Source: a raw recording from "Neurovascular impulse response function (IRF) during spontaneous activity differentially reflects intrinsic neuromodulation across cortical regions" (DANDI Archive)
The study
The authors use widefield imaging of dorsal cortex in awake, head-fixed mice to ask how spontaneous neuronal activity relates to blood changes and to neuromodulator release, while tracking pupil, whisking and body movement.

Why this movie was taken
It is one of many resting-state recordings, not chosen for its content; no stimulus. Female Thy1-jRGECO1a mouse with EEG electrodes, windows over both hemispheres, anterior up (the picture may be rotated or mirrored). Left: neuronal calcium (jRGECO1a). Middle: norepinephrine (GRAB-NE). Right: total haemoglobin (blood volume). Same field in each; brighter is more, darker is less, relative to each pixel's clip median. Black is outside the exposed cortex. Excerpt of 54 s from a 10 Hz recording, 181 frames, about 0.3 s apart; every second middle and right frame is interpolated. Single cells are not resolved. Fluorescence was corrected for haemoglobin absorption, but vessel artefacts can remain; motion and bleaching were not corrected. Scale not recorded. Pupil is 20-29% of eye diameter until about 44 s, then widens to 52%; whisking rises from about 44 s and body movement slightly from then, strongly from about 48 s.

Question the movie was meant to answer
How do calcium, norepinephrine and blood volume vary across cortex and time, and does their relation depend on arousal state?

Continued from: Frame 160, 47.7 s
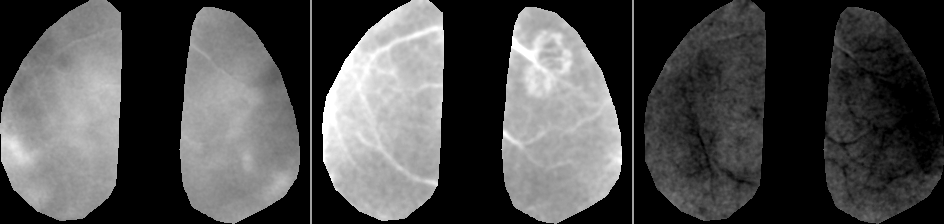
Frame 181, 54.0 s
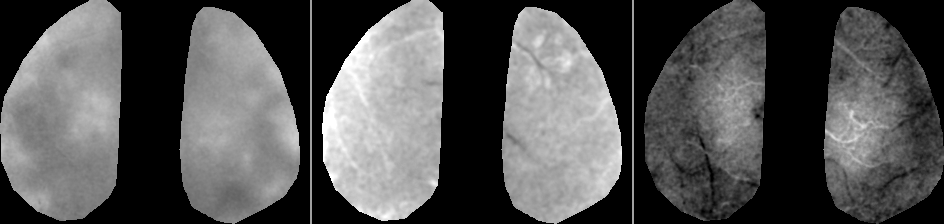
Strong movement accompanies a changed mode of cortical activity: neurons stay active together instead of alternating with silence. jRGECO1a remains high across both hemispheres to 51.3 s, highest in medial-central cortex, probably trunk and limb sensorimotor areas, with a peak at 49.8 s. It falls to a low at 52.2–52.8 s and recovers by 54.0 s. Mean calcium never drops below its median here, whereas earlier it swung across it from frame to frame.

Vessels are most depleted at 48.0 s. Medial ones are swollen by 49.8 s and fullest around 50.4 s. Medial blood remains raised at 54.0 s in one hemisphere and near its median in the other, while lateral and posterior tissue is depleted. Local dilation probably overrides arousal-related constriction where neurons work hardest; posterolateral foci gain little blood. The divergence at 47.7 s was therefore brief medially.

GRAB-NE peaks at 48.0 s, eases by 49.8 s as blood returns, then rises again at 50.4 s just as medial blood is fullest, and is highest of all at 52.2 s. It stays 3–4% above median to the end. That supports sustained norepinephrine release during high arousal rather than absorption. Paired bright-dark vessel edges indicate movement, so vessel lines are weak evidence here.

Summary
Pyramidal neurons drive local circuits, active circuits relax nearby arterioles, and norepinephrine from the locus coeruleus can act on both. During low arousal, until about 44 s, neurons flickered between regional bursts and shared silences, usually in mirror-image areas, so fast that one calcium frame hardly predicted the next. Posterior bursts at 5.7, 15.9, 18.6 and 33.3 s lasted well under a second. Posterior and central blood volume followed calcium best after 0.9–1.5 s, and closely spaced bursts at 18.6–19.2 s and 33.3–34.2 s preceded two of the largest posterior rises.

Beneath this, GRAB-NE ebbed by about 3% from 11 to 39 s as the pupil shrank from 29 to 20%, suggesting growing drowsiness or sleep. Head-fixed mice often fall asleep, with larger blood swings (PMC7758068). GRAB-NE turned upward at 40.2–40.8 s, before the pupil widened, rose to 45.0 s, reversed by 46.2 s, then climbed to 4.6% above median at 48.0 s as blood collapsed. With strong movement, calcium stayed high across the cortex from 47.7 to 51.3 s, most medially, where vessels refilled by 49.8 s. At 54.0 s GRAB-NE is high throughout, and blood is higher medially than laterally, probably because local dilation opposes widespread constriction.

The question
The movie answers partly. Calcium varies fastest and most regionally; blood follows many changes with a lag, but not all (little rise after 6.9–7.2 s). GRAB-NE has a slow, cortex-wide part that follows arousal and faster swings that mirror blood, about −1.1% per µM before 42 s. A mutant sensor in another mouse shows only about −0.1% per µM, so residual absorption probably explains a minority. GRAB-NE does not visibly lead blood at 0.6 s sampling, so constriction by norepinephrine is plausible but not shown. The relation appears to change with arousal: blood fell at 47.7 s while calcium rose, yet coupling returned medially by 49.8 s. One arousal episode, confounded with movement, cannot establish state dependence.

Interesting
1. GRAB-NE tracks the pupil even while the animal is still (correlation 0.92 in 2 s averages before 44 s), and rose 1.4% at 40.2–40.8 s with mean blood unchanged. The locus coeruleus probably wound down, then restarted before overt arousal. I am confident of the tracking, less of sleep; drift or bleaching alone would not recover. The simultaneous EEG would show whether this was NREM sleep, and locus coeruleus units would test the restart.

2. During arousal blood splits by region, higher medially than laterally at 54.0 s, under broadly raised GRAB-NE. Local activity may override adrenergic constriction, or vessels may differ in receptors or supply. The pattern is clear, the mechanism uncertain. Local alpha-adrenergic block, with arteriole diameter imaged during movement, should relieve the lateral loss if constriction causes it.

3. Arousal changed the tempo of cortical firing. Adjacent calcium frames are nearly uncorrelated before 44 s (0.04) but strongly correlated after 48 s (0.86). Norepinephrine may hold neurons out of down-states, though movement itself could sustain firing. Bursts followed lulls no more often than chance here, so simple rebound is not supported at this sampling. Silencing the locus coeruleus during arousal, with faster imaging, would separate these.

